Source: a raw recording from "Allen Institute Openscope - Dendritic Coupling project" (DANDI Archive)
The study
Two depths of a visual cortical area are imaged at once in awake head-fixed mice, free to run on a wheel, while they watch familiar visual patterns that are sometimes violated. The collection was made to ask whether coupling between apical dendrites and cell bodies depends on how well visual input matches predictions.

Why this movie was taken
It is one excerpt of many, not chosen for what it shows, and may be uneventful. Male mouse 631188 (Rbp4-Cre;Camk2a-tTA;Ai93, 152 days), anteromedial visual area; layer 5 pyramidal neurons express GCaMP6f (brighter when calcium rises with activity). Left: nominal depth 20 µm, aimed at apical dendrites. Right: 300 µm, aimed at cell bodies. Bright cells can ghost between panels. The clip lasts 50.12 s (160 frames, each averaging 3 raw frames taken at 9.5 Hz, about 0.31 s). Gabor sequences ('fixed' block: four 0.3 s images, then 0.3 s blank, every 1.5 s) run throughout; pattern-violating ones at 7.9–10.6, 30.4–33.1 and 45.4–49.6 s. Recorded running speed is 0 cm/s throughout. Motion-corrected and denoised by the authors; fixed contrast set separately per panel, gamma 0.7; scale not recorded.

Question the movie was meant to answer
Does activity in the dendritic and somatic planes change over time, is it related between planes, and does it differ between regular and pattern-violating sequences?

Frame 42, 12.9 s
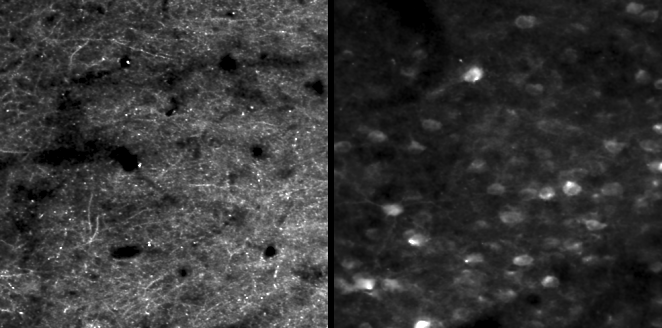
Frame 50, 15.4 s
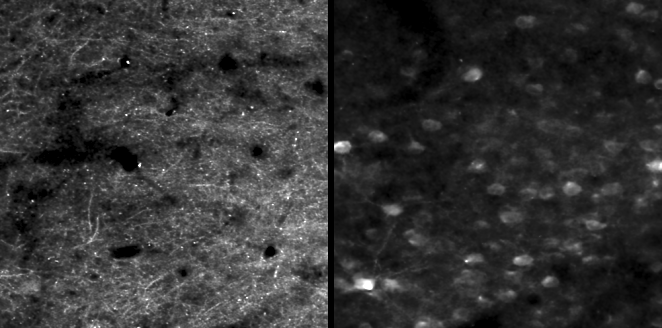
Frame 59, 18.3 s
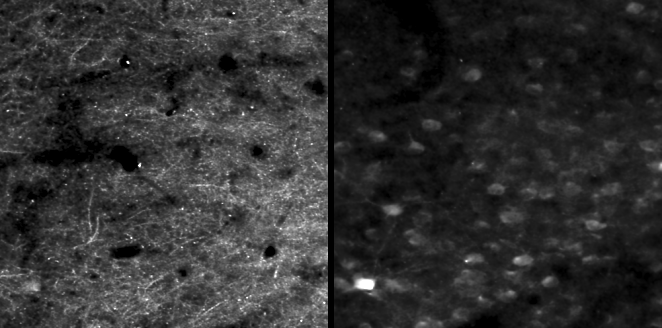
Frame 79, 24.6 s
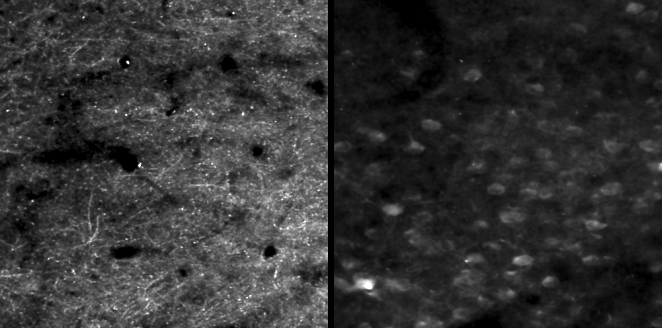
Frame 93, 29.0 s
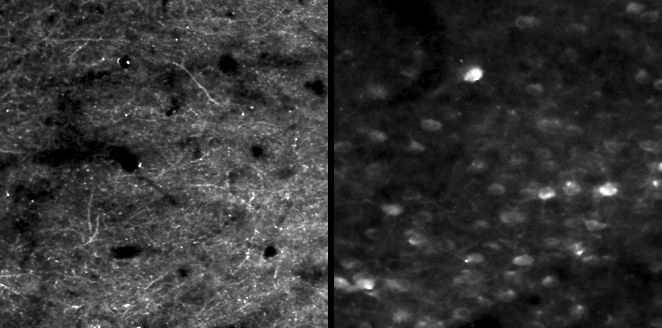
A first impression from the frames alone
The same small group of layer 5 somata appears to fire together twice, 16 s apart. In the close-ups, four somata brighten together at 12.9 s: the upper one, two adjacent ones right of centre, and a lower-left one. At 29.0 s cells at the same four positions brighten again, the lower-left one weakly. My notes treated these as separate joint events. Both fall in regular sequences, at different phases of the 1.5 s cycle (about 0.5 and 0.1 s after sequence onset), and most neighbours stay dim both times. Recurrence of one subset suggests a preferred ensemble, set by shared input or recurrent coupling, rather than random overlap. The axial shift means the right-hand cell at 29.0 s could be a neighbour at a slightly different depth.

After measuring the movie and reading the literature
Five deep neurons brighten together twice, 16 s apart
Five of 52 active deep-layer nerve cells in a resting mouse's visual cortex brightened within about a second of each other on two occasions 16 seconds apart, but both fell in spells when many cells were active, and the evidence that they are a special group is fragile.

Missing tests come first. The excerpt cannot give a full-session recurrence count, pupil or face state, image identity, connectivity or a z-stack. The leave-one-out test came out against a strong claim: without any one of the five cells, no state-preserving test is significant (0 of 5).

The first reader's observation holds. At 12.9 s four deep cell bodies brighten: one beside the large vessel shadow, two right of centre, one lower left. At 29.0 s the same positions brighten again, and a fifth soma near the top joins both times. Outlines correlate at 0.91-0.98 for four cells and 0.82 for the fifth, whose crop includes a bright neighbour. They are very probably the same five cells.

The repeat is loose. The upper cell was already active and only rose again. Two cells were less than half as strong the second time, one far stronger. Nine and ten of 52 active cells started in the two windows; five were shared. Two of the five also fire alone, and the firing order does not significantly repeat (p=0.12).

This is the largest overlap in the curated clip at the main setting. Independent circular shifts give p=0.002, but activity comes in spells, so that null is too easy. Stricter shuffles give p=0.016-0.056. Across 12 settings, the within-spell shuffle is below 0.05 in eight. The excess is suggestive and fragile.

Could processing have made it? Projection: each panel is a single plane, so none was applied. Three-frame averaging (0.31 s) blurs order and can make near-coincidences look simultaneous, but cannot create events 16 s apart. The authors' denoising could smooth time courses; linking five well-separated cells would be unexpected, though raw data were not available. Excerpting matters most: 50 s allows only two repeats. Shifts are at most 0.1 px. Background correlation falls in both spells, so a small focus change is not fully excluded, although the change map shows soma-shaped brightening.

Three or more of the five start in only 2 of 35 stimulus cycles, so simple sequence locking is unlikely. The mouse was not running. I infer shared, state-like input recruiting partly overlapping cells; cause and mechanism are untested.

In 0 of 3 other movies could these cells be followed. Some recurring subset beats circular shifts in 3 of 3 but all stricter nulls in only 1 of 3, without dendrite removal.

No paper from this dataset was found. The nearest opened paper, PMC8376248, shows recurring layer 2/3 ensembles in awake visual cortex over weeks. What remains new is a two-repeat layer 5 example in area AM: a new case of a known kind.

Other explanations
1. Chance overlap within two high-activity spells (about 35%). For: onsets cluster at idx 32-55 and 85-97; 34 and 18 curated cells fire in the two spells, 11 in both; 0 of 5 leave-one-out tests survive. Against: p<0.05 in 8 of 12 within-spell settings.
2. Preferred ensemble through recurrent coupling (about 7%). Not testable here. For: A, B and T have only joint onsets at the main threshold. Against: two repeats, half of each set differs, and the firing order does not significantly repeat (rho 0.7, exact p=0.12).
3. Gabor-driven response (about 5%). Three or more of the five start in only 2 of 35 stimulus cycles, at different phases. Image identity is unavailable, so a rare shared image is not excluded.
4. Processing, motion, focus or ghosts (under 5%). See the full report. Shifts are at most 0.1 px; the change map is soma-shaped without paired dark edges. Against this dismissal: quiet-pixel correlation falls from about 0.95 to 0.83-0.87 during both spells, as either activity or a small focus change would give. Ghosts run from deep to shallow (slope 0.035-0.055 in 4 of 5 cells).
5. Different overlapping cells (under 5%): outlines match, B least surely.

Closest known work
Nearest, passages opened: PMC8376248. Coactive ensembles recur in spontaneous and visually evoked activity in awake mouse visual cortex and exceed circular-shift surrogates; it cites earlier reports. Same: recurring coactive pyramidal sets. Different: layer 2/3, long recordings, many repeats over weeks. Left as new: only a layer 5, area AM example, n=2 repeats in one clip.
PMC10860604 (passages opened): same stimulus family, Rbp4 layer 5 in V1; different question.
PMC11015011 (abstract only): stimulus-linked ensembles in awake mice.
PMC10372447 (abstract only): layer 5 corticocollicular population activity within ensembles, auditory cortex.
PMC13326863 (abstract only): whisking without locomotion goes with twitches and pupil dilation; relevant to the state rival.
PMC8853659 (one passage): human MEG arousal; not a direct match.

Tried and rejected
Uncurated overlap: its top pair (idx 48/127) was one neuron's dendrites counted as many cells, so arbor pieces were removed by hand.
Leave-one-out: 0 of 5 versions significant.
Fixed order: rho 0.7, exact p=0.12, with U's second event a re-rise; claim dropped.
Following cells into same-mouse movies: fields do not match.
Left-panel map similarity (0.167, 99.4th percentile): not independent, because deep cells ghost there. The right-panel map match was only at the 98th percentile, and other pairs reached 0.895.
Quiet-pixel correlation: cannot separate focus from calcium.
Corrected from my first draft: the 15983780 pair is about 3.1 s apart, when recorded speed was about 0-1 cm/s, not during running.
Cannot be run here: full session, state-matched null with pupil/face, image identity, connectivity, z-stack.

